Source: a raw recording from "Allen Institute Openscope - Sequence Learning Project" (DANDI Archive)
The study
Head-fixed mice on a running wheel passively watch three 2 s natural movie clips (A, B, C) while multi-plane two-photon imaging records four visual cortical areas at two depths each. Sessions in random order come before and after training with the fixed sequence A-B-C.

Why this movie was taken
One of many recordings in the collection, not chosen for what it shows, and possibly uneventful. Training session, A-B-C repeats 451-461 of 500, 45 min in; one earlier training session on record. Awake female mouse 688425, 146 days, Cux2-CreERT2;Camk2a-tTA;Ai93; lateromedial visual cortex (LM), 275 µm deep. GCaMP6f in upper-layer excitatory neurons brightens when a cell fires. Left: fluorescence, fixed contrast. Right: dF/F against each pixel's median in this clip, black 0% to white +81%, more smoothed; flickering speckle is noise. 142 frames over 59.32 s (about 0.42 s each, 4 raw frames averaged, so fast events blur); 1.21 µm per pixel. Motion-corrected by the authors; no bleaching correction by the preparers. Clips run back to back: B is on at 0 s, then C 0.8, A 2.8, B 4.8 s, the cycle repeating about every 6 s. The mouse runs throughout (3 s means 18-33 cm/s).

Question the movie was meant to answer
Does activity of LM neurons relate to the clips or their order in a repeated sequence, and do cells come to predict it?

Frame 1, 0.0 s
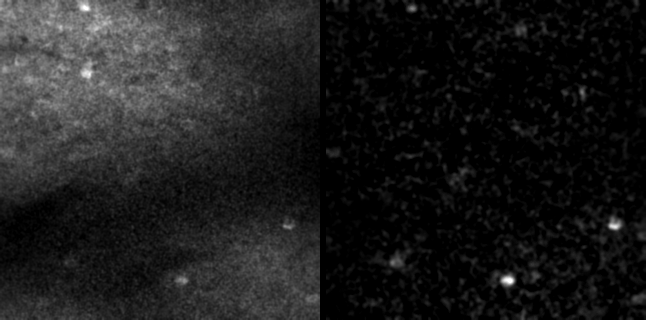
The tissue is a sheet of upper-layer excitatory neurons in LM, a higher visual area that gets input from V1 and from feedback and running-related pathways. When one of these neurons fires, calcium enters through voltage-gated channels and binds GCaMP6f, so its soma brightens quickly and fades over about a second. In other work on mouse layer 2/3, firing is sparse, with few cells active at any moment. The experiment asks whether cells follow particular clips or come to anticipate their order. After more than 450 repeats today, the sequence should be very familiar.

Late in clip B, while the mouse runs, most of the population is quiet. Two somata on the far side of the dark band stand well above their own medians, and a weaker patch near them and a cell at the opposite edge are slightly raised, so a handful of neurons have probably just fired. Another soma amid the bright neuropil glows but shows almost no dF/F, so its brightness is its usual level here, from high indicator content or sustained calcium. The diffuse glow comes from unresolved dendrites and axons; the dark band is probably the shadow of an overlying vessel, which weakens signal there. One frame cannot tie any cell to B or to the coming C; that needs responses recurring every 6 s.

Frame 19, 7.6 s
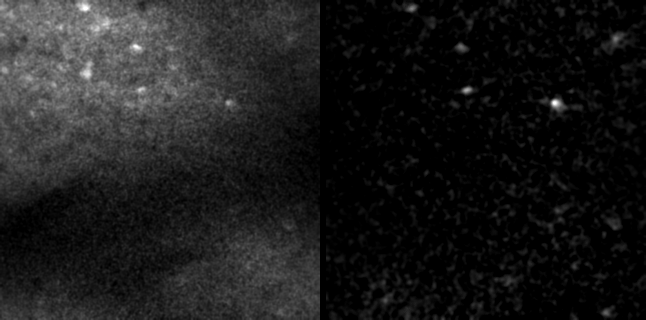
Different small sets of neurons fire as the clips change, and a few cells give the first hint of timing to the sequence. The soma nearer the edge beyond the dark band, active late in B at the start, falls to near baseline within about 1.3 s, stays quiet through the rest of C and A, then brightens again at 5.9-6.7 s, late in the next B. By now, about 0.8 s into C, it has mostly faded. That fits input driven by a B scene, but one repeat could be chance, and late B also precedes C, so anticipation cannot be separated from a visual response. Its partner returns only weakly, so any shared drive is unreliable.

A soma in the bright neuropil flares at 6.7 s, at the B-to-C change, and is still raised now beside two others. One of these, on the neuropil's dim flank, was also weakly raised at 1.7 s, the same 0.8-0.9 s into the previous C, so a C scene may drive it. The cell at the far edge of the neuropil flares in both A and B, so it is not clip-specific here; running or internal input may contribute. The steadily bright soma keeps its usual level.

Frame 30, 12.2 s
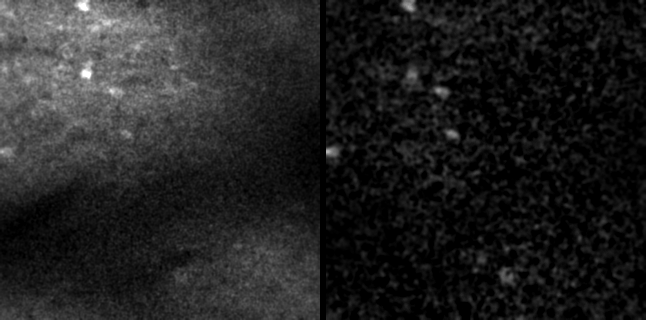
Activity passes from one small set of LM neurons to another as the clips change. The three somata raised early in C fade within about a second. Late in C, a different soma in the neuropil fires strongly at 8.4 s, with a weaker one beyond the dark band. Both are dimming by 8.8 s and near baseline by 10.1 s, the fall expected as calcium is cleared after a brief burst.

At the neuropil's far edge, a soma flares at 10.5 s, late in A, and the site stays bright until 11.8 s, 1 s into B, before mostly fading by 12.2 s. The first signal is centred about 6 µm from the cell with visible dendrites that flared in the earlier A and B, so a touching neighbour probably fires first and the earlier cell may join in B. Late A scenes, the change to B, anticipation or running could drive them.

Late in B now, the cell that marked the previous two late-B moments is not clearly active, which weakens that link. Several other somata are modestly raised, including the usually steady one, while the neuropil glow rises about 5%; shared input is likely, though a slight focus shift could contribute.

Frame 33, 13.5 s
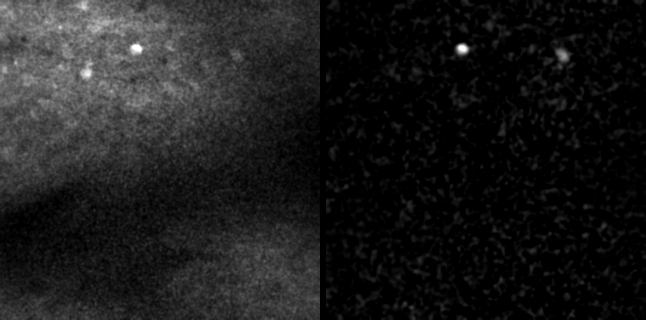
One LM neuron now dominates while the others go quiet, and it fires in phase with the sequence. A soma in the bright neuropil rises steeply at about 12.6 s, around the B-to-C change, and stays high through 13.5 s. Its position matches the soma that flared at 6.7 s, at the previous B-to-C change, so it is probably the same neuron returning. Its signal outlasts the roughly one-second fade of a brief burst only if firing continues, so it probably fired repeatedly into early C. Its rise appears just before C, but the frame's averaging window may span the change, so late-B scenes, C onset and anticipation all remain possible.

A second soma, beyond the neuropil's dim flank, brightens only at 13.5 s, about 0.7 s into C. It is not one of the three raised at this phase of the previous C, so only part of that set has returned.

Most of the modest late-B signals drop together with the neuropil glow within 0.4 s. That is quick for calcium clearance, but the steady tissue texture is unchanged, so the end of a shared input is as likely as a focus shift. The soma at the tissue edge stays bright longer and fades by 13.5 s, more like a real transient.

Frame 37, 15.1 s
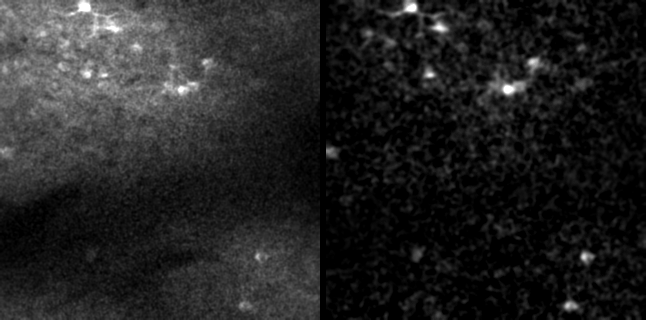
Many LM neurons brighten together just after A begins, after a C in which only a few somata were active in turn. The cell that dominated at the B-to-C change falls by 13.9 s and is near baseline by 14.3 s, so its burst probably ended early in C. Another soma then fires late in C, at 14.3-14.7 s. The soma that fired at that phase of the previous C lay about 100 µm away and is silent now, so late-C firing has moved to a different neuron.

At 15.1 s, about 0.3 s into A, several somata flare on both sides of the dark band, one with its dendrites visible, and the neuropil glow rises about 6%. Strong firing could load dendrites with calcium, and shared input from A's onset or running could recruit these cells. The late-C soma falls to about a third of its peak in one frame, fast but possible for GCaMP6f after a short burst. The steady tissue texture does not change, so a focus shift is a weaker alternative than shared input. No comparable burst was noted at the previous A onset.

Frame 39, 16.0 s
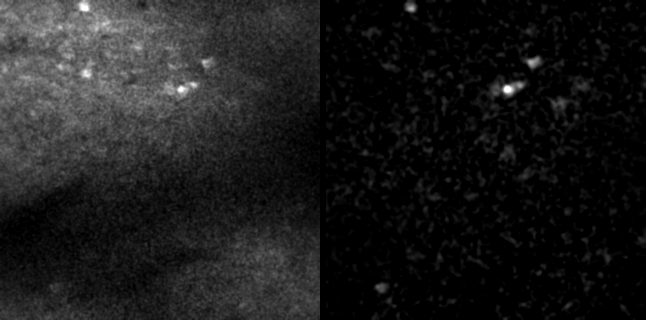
A tight local group of LM neurons carries the activity into early A while the wider burst collapses. In the bright neuropil, one soma and its close neighbours, plus another soma a short distance away, brighten further to a peak at 15.6 s, about 0.8 s into A, then dim by 16.0 s with the central soma still high. This rise and fall looks like real firing, probably from shared A-driven or running-related input, although touching spots could partly be one cell's processes or scattered light.

Most other cells raised at 15.1 s drop sharply by 15.6 s, as do the visible dendrites and the neuropil glow, though one soma beyond the dark band stays raised. Thin dendrites can clear calcium faster than somata, and the steady texture of the tissue stays in place, so a brief shared input that has ended explains this at least as well as a focus shift. A population-wide response to A's onset therefore remains possible but unproven. The soma beside those dendrites fades more gradually. No comparable group was noted early in the previous A, so a reliable link to A is also unproven.

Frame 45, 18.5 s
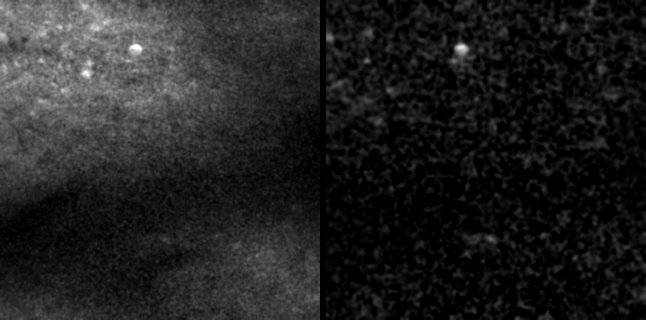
LM's activity passes from the early-A group to different neurons as B begins. The clustered cells near the bright neuropil's edge fall steeply by 16.4 s and are near baseline by 16.8 s. The close neighbour had already lost nearly half its peak by 16.0 s, when the central soma was still high; this unequal decay favours separate cells over scattered light.

After B starts at 16.8 s, a soma flares by 17.2 s, stays high at 17.7 s and fades to near baseline by 18.5 s, probably after a short burst. It is the same cell that fired late in the last C, at 14.3-14.7 s, so B's opening scenes alone do not explain it; running or internal drive may contribute. A soma beside the steadily bright cell peaks more briefly at 17.2 s, and a third is raised only at 18.1 s.

Now, 0.3 s before C, the neuron that fired at the last two B-to-C changes has brightened again, already close to its full signal. A frame this early holds little or none of C, so its firing probably starts in the last few tenths of a second of B. Late-B scenes could drive it as readily as anticipation of C. The late-B cell beyond the dark band is again not clearly active.

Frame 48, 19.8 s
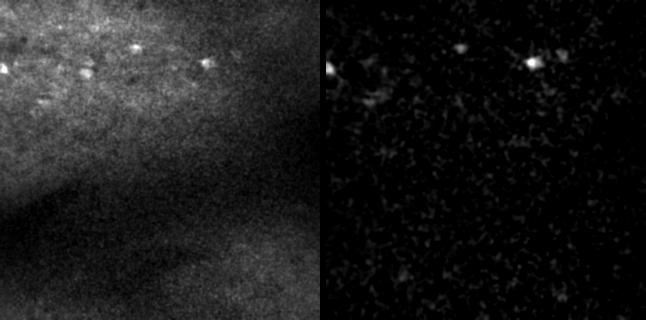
LM's activity passes from the neuron that fires around the B-to-C change to others during C's first second. That soma, now active at its third successive change, peaks at 18.9 s, just after C begins, then fades over the next second, as expected when firing wanes and calcium is cleared. A second soma, near the neuropil's dim flank, is weakly raised at 18.9 s and climbs through 19.4 s to a strong signal at 19.8 s. GCaMP6f rises much faster than that, so this cell probably kept firing, or fired more, as C unfolded.

The climbing cell belonged to the group that fired early in A at 15.6 s, so it is not driven by A alone. The flank cell that followed the change in the previous C is only weakly raised now. The first step of the order therefore repeats with the same neuron, but the second does not, and running could still contribute.

Another soma, at the tissue edge, flares only at 19.8 s. A ring-shaped soma, its nucleus probably free of indicator, is raised only at 18.9 s, so a brief focus shift could explain it.

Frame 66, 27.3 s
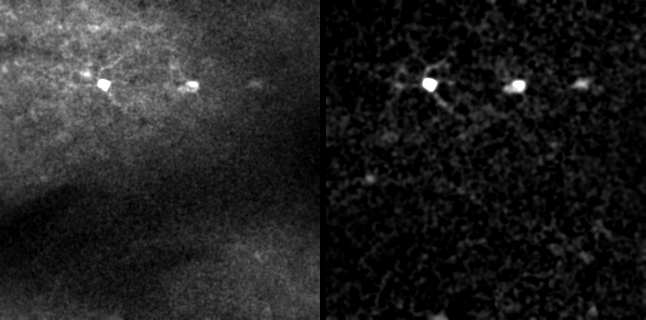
LM repeats sequence-linked firing: the same neurons return at the same clip changes. After the last C, the soma that climbed through it brightens again at 21.9 s, 1.1 s into A, beside a second member of the group seen at 15.6 s. The B-to-C neuron is near baseline through A and B, then strongly active at 24.8 s, its fourth successive change at a matching position; late-B scenes, C onset or anticipation could drive it.

Now, 0.5 s into A, an intensely active soma shows proximal dendrites, probably loaded with calcium by backpropagating spikes. It was weakly raised at 26.1 s and strong by 26.5 s, before A began, so late-C input or other drive starts its firing and A can only add to it. Nearer the neuropil's edge, two touching somata of the 15.6 s group flare, with a fainter one beyond. These have now been active in three successive As, counting the partial return at 21.9 s, which supports an A response, though the neuropil glow rises too, leaving shared input, focus shift or running possible contributors.

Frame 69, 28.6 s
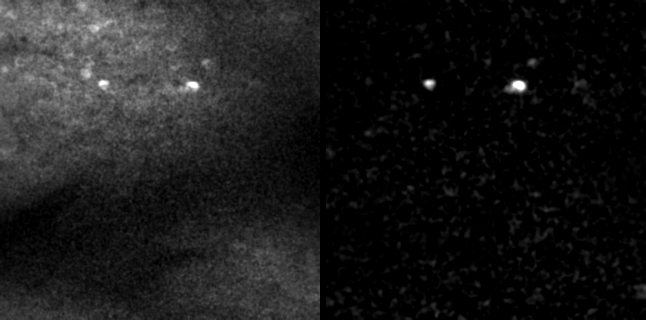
A small LM ensemble keeps firing through the middle of clip A, then winds down just before B. The cell with visible dendrites stays strong to 28.2 s, while its dendrites are mostly gone by 27.8 s. Thin processes have more membrane per volume and probably clear calcium faster; because the soma persists, focus loss alone is a poorer explanation.

The pair near the neuropil's edge strengthens at 27.8 s, joined by a soma beside it that was not evident at 27.3 s. That neighbouring soma is nearly gone by 28.6 s and the pair's dimmer member has weakened, while its main soma stays high, so it probably fired longest or hardest. The fainter site beyond fades gradually.

This peak, about 1 s into A, is close to the 0.8 s seen at 15.6 s, which supports A-linked drive, though running remains possible. The background also drops at 28.6 s, so some of the final dimming may be optical. No new cell anticipates B.

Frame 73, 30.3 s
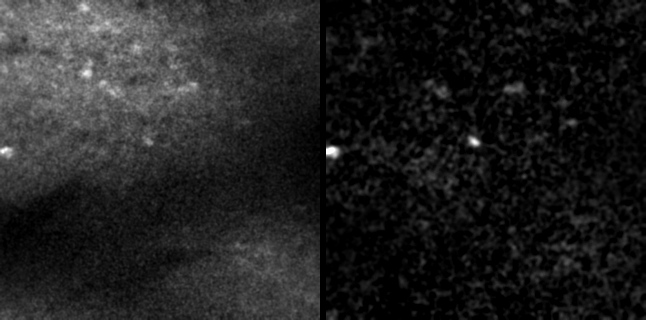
LM's mid-A ensemble winds down across the change to B, and different neurons take over as B runs. The two strong somata dim steadily from 28.6 to 29.4 s and leave only faint diffuse signal by 29.9 s. This gradual decline fits calcium clearance after firing stopped near the end of A, and weakens the optical explanation I raised for their dimming.

At the field's edge, one soma brightens modestly 0.2 s into B and fades within about a second. It did the same, more weakly, in the first 0.6 s of B at 5.0, 10.9 and 23.1 s, so B's opening scenes probably drive it. A separate neighbour is barely raised at 29.4 s, bright at 29.9 s and brighter still at 30.3 s, so it probably fires repeatedly through mid-B, although part of it may lie outside the field.

Another soma, on the neuropil's dim flank, brightens only at 30.3 s, about 0.5 s before C. Late-B scenes, running or anticipation of C could drive it. Background dF/F rises diffusely in that frame, so shared neuropil input or a slight focus shift may add to the faint signals, but hardly explains so focal a flare.

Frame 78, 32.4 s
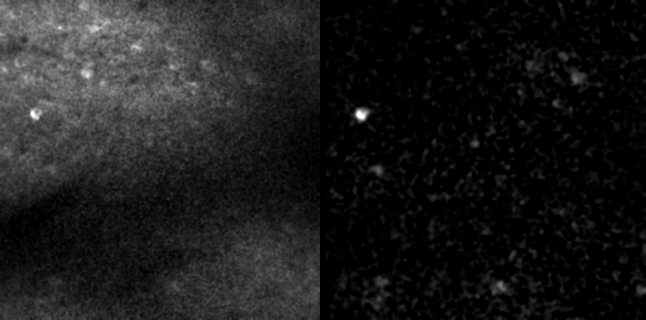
LM hands activity from late-B neurons to a new set as C runs, then recruits one more just before A. The dim-flank soma drops almost to baseline by 30.7 s, so it probably fired only a brief burst. It does not build through C. The edge soma stays high to 30.7 s, then fades over about a second, as expected when repeated firing stops and calcium is cleared.

The B-to-C neuron in the bright neuropil flares at 30.7 s, dips, then brightens again at 31.6 s, suggesting two bursts. Its position matches the cell active at the four preceding changes, so this is its fifth in a row. Such regularity makes running an unlikely sole cause and favours input tied to the clips, either from late-B scenes or from anticipation of C.

At 32.4 s, about 0.4 s before A, a quiet soma fires abruptly, its ring shape consistent with indicator excluded from the nucleus. It is the cell that fired 1.6 s into C at 8.4 s, now at the same phase, although it was at most weakly raised in the Cs between. Late-C scenes could drive it as readily as anticipation of A.

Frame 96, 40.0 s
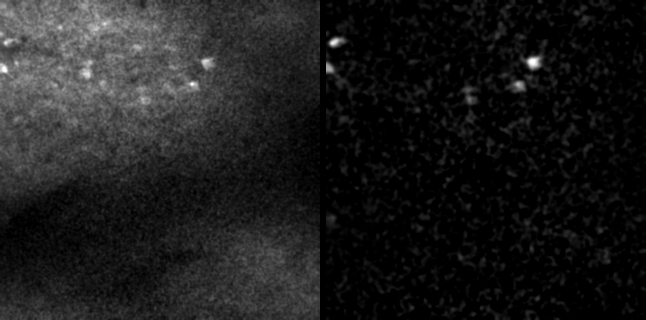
LM repeats part of its clip-A pattern while firing at the other clip changes varies between cycles. A soma near the bright neuropil's edge, the one active in the last three As, is strong from A's onset at 32.8 s, peaks at 34.1 s with a neighbour rising at 34.5 s, and is near baseline by 35.8 s. It is strong again at 40.0 s, 1.2 s into the next A, and its neighbour is raised too. A-driven input gains support, although running or internal drive could still contribute. A second strong early-A soma is barely raised at the matching time, so recruitment is selective or unreliable.

Mid-B, a soma flares at 35.3-35.8 s at a different tissue edge from the one active in the previous B, so these are different neurons. At the B-to-C change the neuron that had fired at five in a row is barely raised; another neuropil soma, which fired early in C at 7.6 s, fires at 36.6-37.4 s instead, and an edge soma across the dark band flares at 37.4 s. The ring-shaped late-C cell is silent late in this C, where a different soma fires, so neither cell marks this moment reliably.

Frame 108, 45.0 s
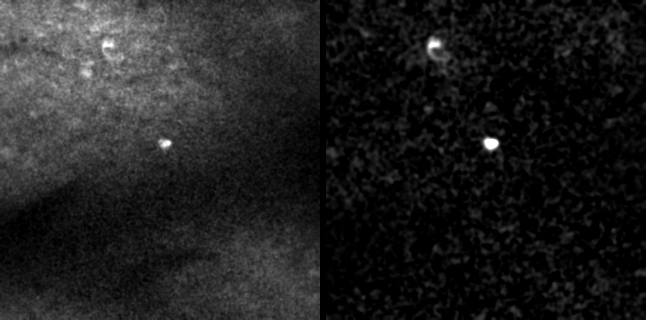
LM hands activity from its mid-A cells to one strongly firing neuron late in C. As the main A soma dims from 40.0 s, its touching-distance neighbour brightens past it at 40.4 s and fades by 41.7 s, into B. As at 34.1-34.5 s, the neighbour peaks about 0.4 s later, so the two are separate cells with different timing within A.

At 41.2-41.7 s, 0.4-0.9 s into B, an edge soma flares at the site that fired at 35.3-35.8 s and, early in the movie, at 5.5-5.9 s, all near this phase of B. The field barely shifts, so tissue movement is an unlikely cause and B-linked drive is plausible, though the site has also fired in A. Across the dark band, the edge soma that flared early in the previous C peaks at 43.3-43.8 s. The usual B-to-C neuron stays weak, reaching only a modest signal at 43.8 s.

A dim-flank neuron, silent at 43.3 s but modestly active late in the previous C, is very bright at 44.2 s and remains so 0.2 s into A, probably from strong or repeated spiking. Late-C scenes, anticipation of A or running could drive it. A ring-shaped soma is newly active just after A begins, probably with indicator excluded from its nucleus.

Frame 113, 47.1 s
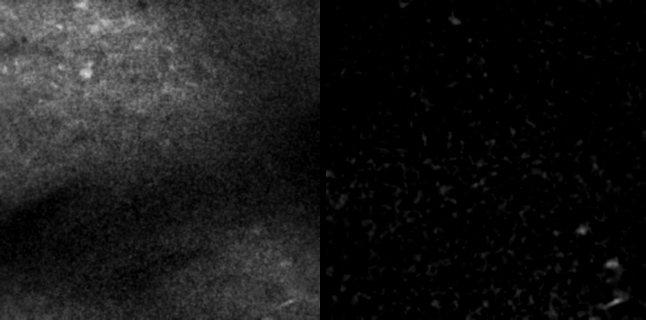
LM's clip-A ensemble largely fails to appear this time, so its drive from A looks unreliable. The strong late-C cell on the dim flank and the ring-shaped cell that began at A's onset both dim stepwise from 45.0 s and are near baseline by about 46.7 s and 46.3 s, as expected when firing stops and calcium is cleared. About 1 s into A, when a local group was strong in earlier cycles, no comparable group fires. A few flank somata are only weakly raised at 46.3 s. Inputs, adaptation or internal state may vary between repeats, or a focus change could hide the cells.

Late in A, somata at two opposite tissue edges flare and fade, though edge signals are prone to movement. Beyond the dark band, a thin process and a nearby soma appear at 46.7 s, before B starts, and persist 0.3 s into B. Calcium entry into a dendrite is possible, but background dF/F falls as they persist, so a shift of the focal plane is a serious alternative.

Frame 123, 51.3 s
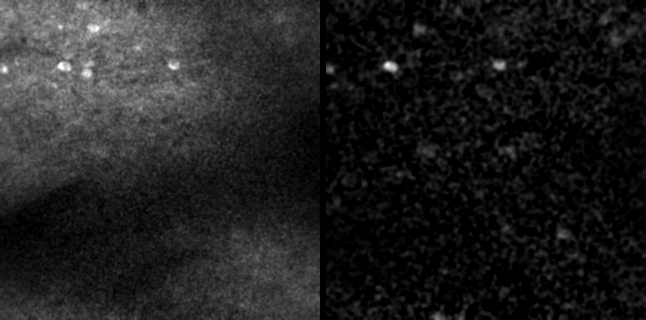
LM fires only modestly around the B-to-C change, then one edge neuron fires strongly through most of C and others are recruited around A's onset. Mid-B, the tissue-edge site active in earlier Bs is raised again at 47.5-48.0 s. A dim-flank soma peaks at 48.4 s, about 0.5 s before C; it lies apart from the flank cell that fired late in an earlier B. The B-to-C neuron is moderately raised at 48.4-48.8 s, well below its earlier peaks, and is quiet by 49.2 s. A different edge soma flares strongly at 48.8 s. The change thus still recruits the usual cell, but weakly.

Another edge soma is intensely bright from 49.6 s, 0.7 s into C, with a short process visible, stays high to 50.9 s and is weak by 51.3 s. It sits where an edge soma fired through 19.8-21.0 s of an earlier C, so C scenes may drive it, though not in every cycle. A second soma flares at 50.5-50.9 s, before A, and also dims.

Now, 0.5 s into A, a soma beside the steadily bright cell fires strongly. A soma nearer the neuropil's edge is also active, but it was raised in B and before A began, so A alone cannot explain it; running or internal drive may contribute.

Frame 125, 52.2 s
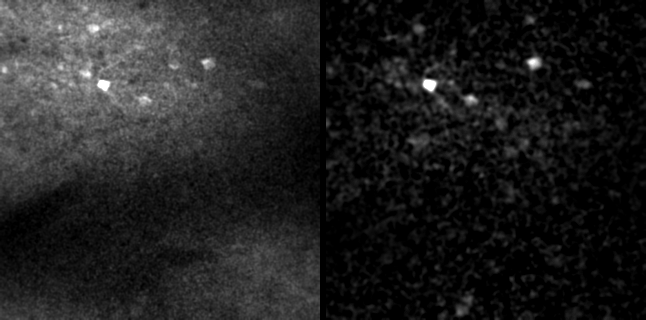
LM switches to a new set of neurons in the second half of A, and its A-linked firing partly returns after the weak previous cycle. The soma beside the steadily bright cell falls sharply by 51.7 s, and the one nearer the neuropil's edge fades by 52.2 s, as expected when brief bursts end. At 52.2 s, about 1.3 s into A, a different soma flares intensely with proximal processes visible, probably as strong spiking carries calcium into its dendrites. Another fires near the neuropil's edge, with a weaker soma between them and a faint one beyond.

The intense soma, the one near the edge and the faint one match cells that fired in A at 27.3-28.2 s. The touching pair that was strong then is silent, and the soma between is new, so only part of the ensemble returns. Its drive from A is intermittent and its timing loose, so internal state or running may gate it. The intense cell also began before A last time, which makes it a poor marker of A alone. Neuropil also rises, so shared input or a slight focus shift may contribute. B starts in about 0.7 s, but late-A scenes explain this firing as well as anticipation.

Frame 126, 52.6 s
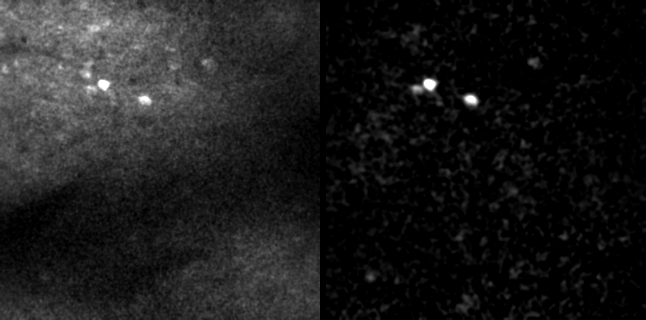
LM's late-A activity narrows to a tight trio of neurons just before B. The soma that flared at 52.2 s stays intense, while the weaker cell between it and the neuropil's edge climbs to a similarly strong signal. That cell has probably fired a fresh burst late in A, which extends this ensemble's activity past the 1 s phase seen in earlier cycles. A third soma, touching the strong one, is newly raised; it is offset and dimmer, so it is probably a separate neighbour, although scattered light or a process of the strong cell could add to it.

The edge soma drops to a faint remnant within 0.4 s, the weak site beyond it disappears and the strong cell's processes mostly fade. Neuropil falls too, so a focus shift may exaggerate these losses, but it hardly explains the middle cell's simultaneous rise. The members thus fire with different timing. With B 0.2 s away, late-A drive, running and anticipation all remain possible.

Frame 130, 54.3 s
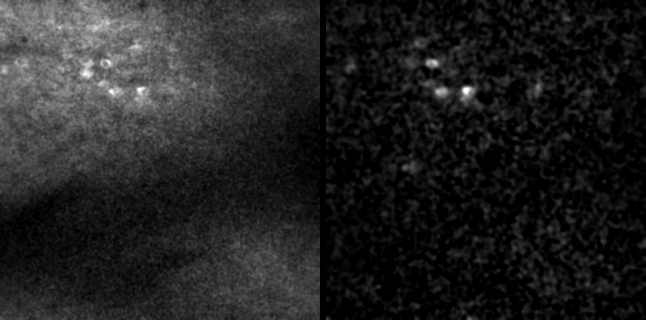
LM's late-A trio winds down through the first half of B, then a different local set appears about 0.5 s before C. The cell nearer the neuropil's edge, the last to rise, falls first: it is weak by 53.0 s and gone by 53.4 s, so it probably fired only a brief burst. The strongest cell dims more slowly and stays raised until 53.9 s, fitting calcium clearance after heavier firing or a few further spikes. Its dimmer neighbour fades sooner, which supports a separate cell.

At 54.3 s three somata are newly raised beside these sites, one ring-shaped, probably with its nucleus free of indicator. Their displacements differ, so sideways motion does not explain the switch. The brightest sits where a soma fired early in C at 7.6 s and around the B-to-C change at 36.6-37.4 s, so real firing is likely in that cell. The neuropil glow rises in the same frame, as it has late in several Bs, while the steady texture is unchanged, so shared input explains the other two at least as well as a focus shift. Late-B scenes, running and anticipation of C all remain possible.

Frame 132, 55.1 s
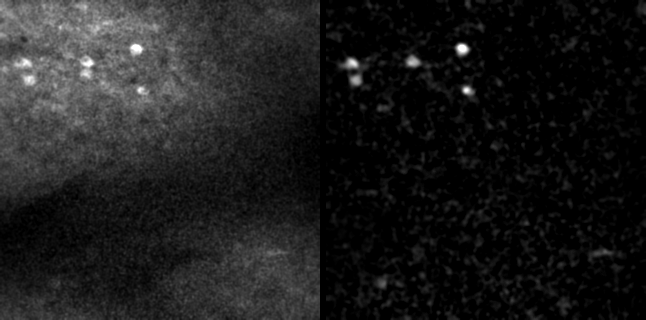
LM recruits a new set of neurons across the change from B to C while most of the late-B set drops out. Of the three somata raised at 54.3 s, only one stays strong 0.3 s into C, which supports real spiking in that cell. The ring-shaped cell fades over about 0.8 s, as expected after a brief burst. The third is gone by 54.7 s, so a very short event or a slight focus shift could explain it.

The B-to-C neuron returns at full strength: it jumps to a very strong signal at 54.7 s and stays high, probably from repeated firing. This is the same soma that was strong at five successive changes up to 30.7 s and weak at the next three, so its timing is precise but its strength varies. It is already at its plateau in the frame just before C, so firing probably starts late in B; late-B scenes and anticipation of C remain inseparable here. Two neighbouring somata near the tissue edge build from weak to clear, and a soma beside the steadily bright cell rises at 55.1 s. Background dF/F falls meanwhile, so general brightening does not explain these rises; C's opening scenes or running could drive them.

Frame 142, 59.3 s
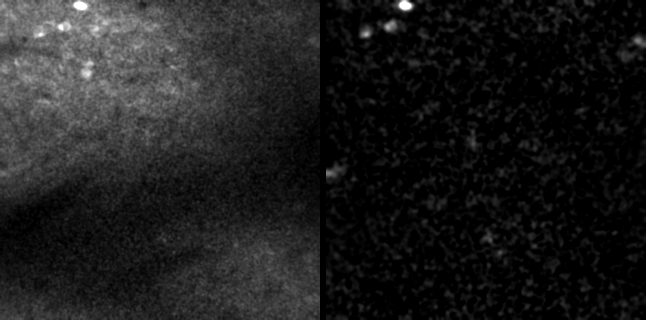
LM moves through a sparse sequence and ends with a new group firing early in B, while the clip-A ensemble again largely fails to appear. Most of the C-onset set has faded by 56.0 s, including its strongest soma, as expected once bursts end; one member stays raised, joined by the dim-flank cell that was also raised near 1 s into C at 1.7, 7.6, 13.9, 32.0 and 37.9 s. At 56.4 s, about 0.4 s before A, two other somata flare strongly, and both have fired late in C before: the one beside the steadily bright cell at 26.5 s, and the other at 8.4 and 32.4 s, always 1.5-1.6 s into C. Both fade early in A. Some neurons therefore mark late C intermittently, whether driven by its scenes or by anticipation of A.

At 1.3 s into A only faint sites remain, and a ring-shaped soma rises late in A. Drive from A therefore looks intermittent even after hundreds of repeats; adaptation or internal state could contribute.

Now, about 0.5 s into B, an intensely bright edge soma and two nearby cells are active. The edge soma sits where one fired late in A and into B at 10.5 s, and also late in A at 46.3 s, so its timing favours the A-to-B change but is irregular.

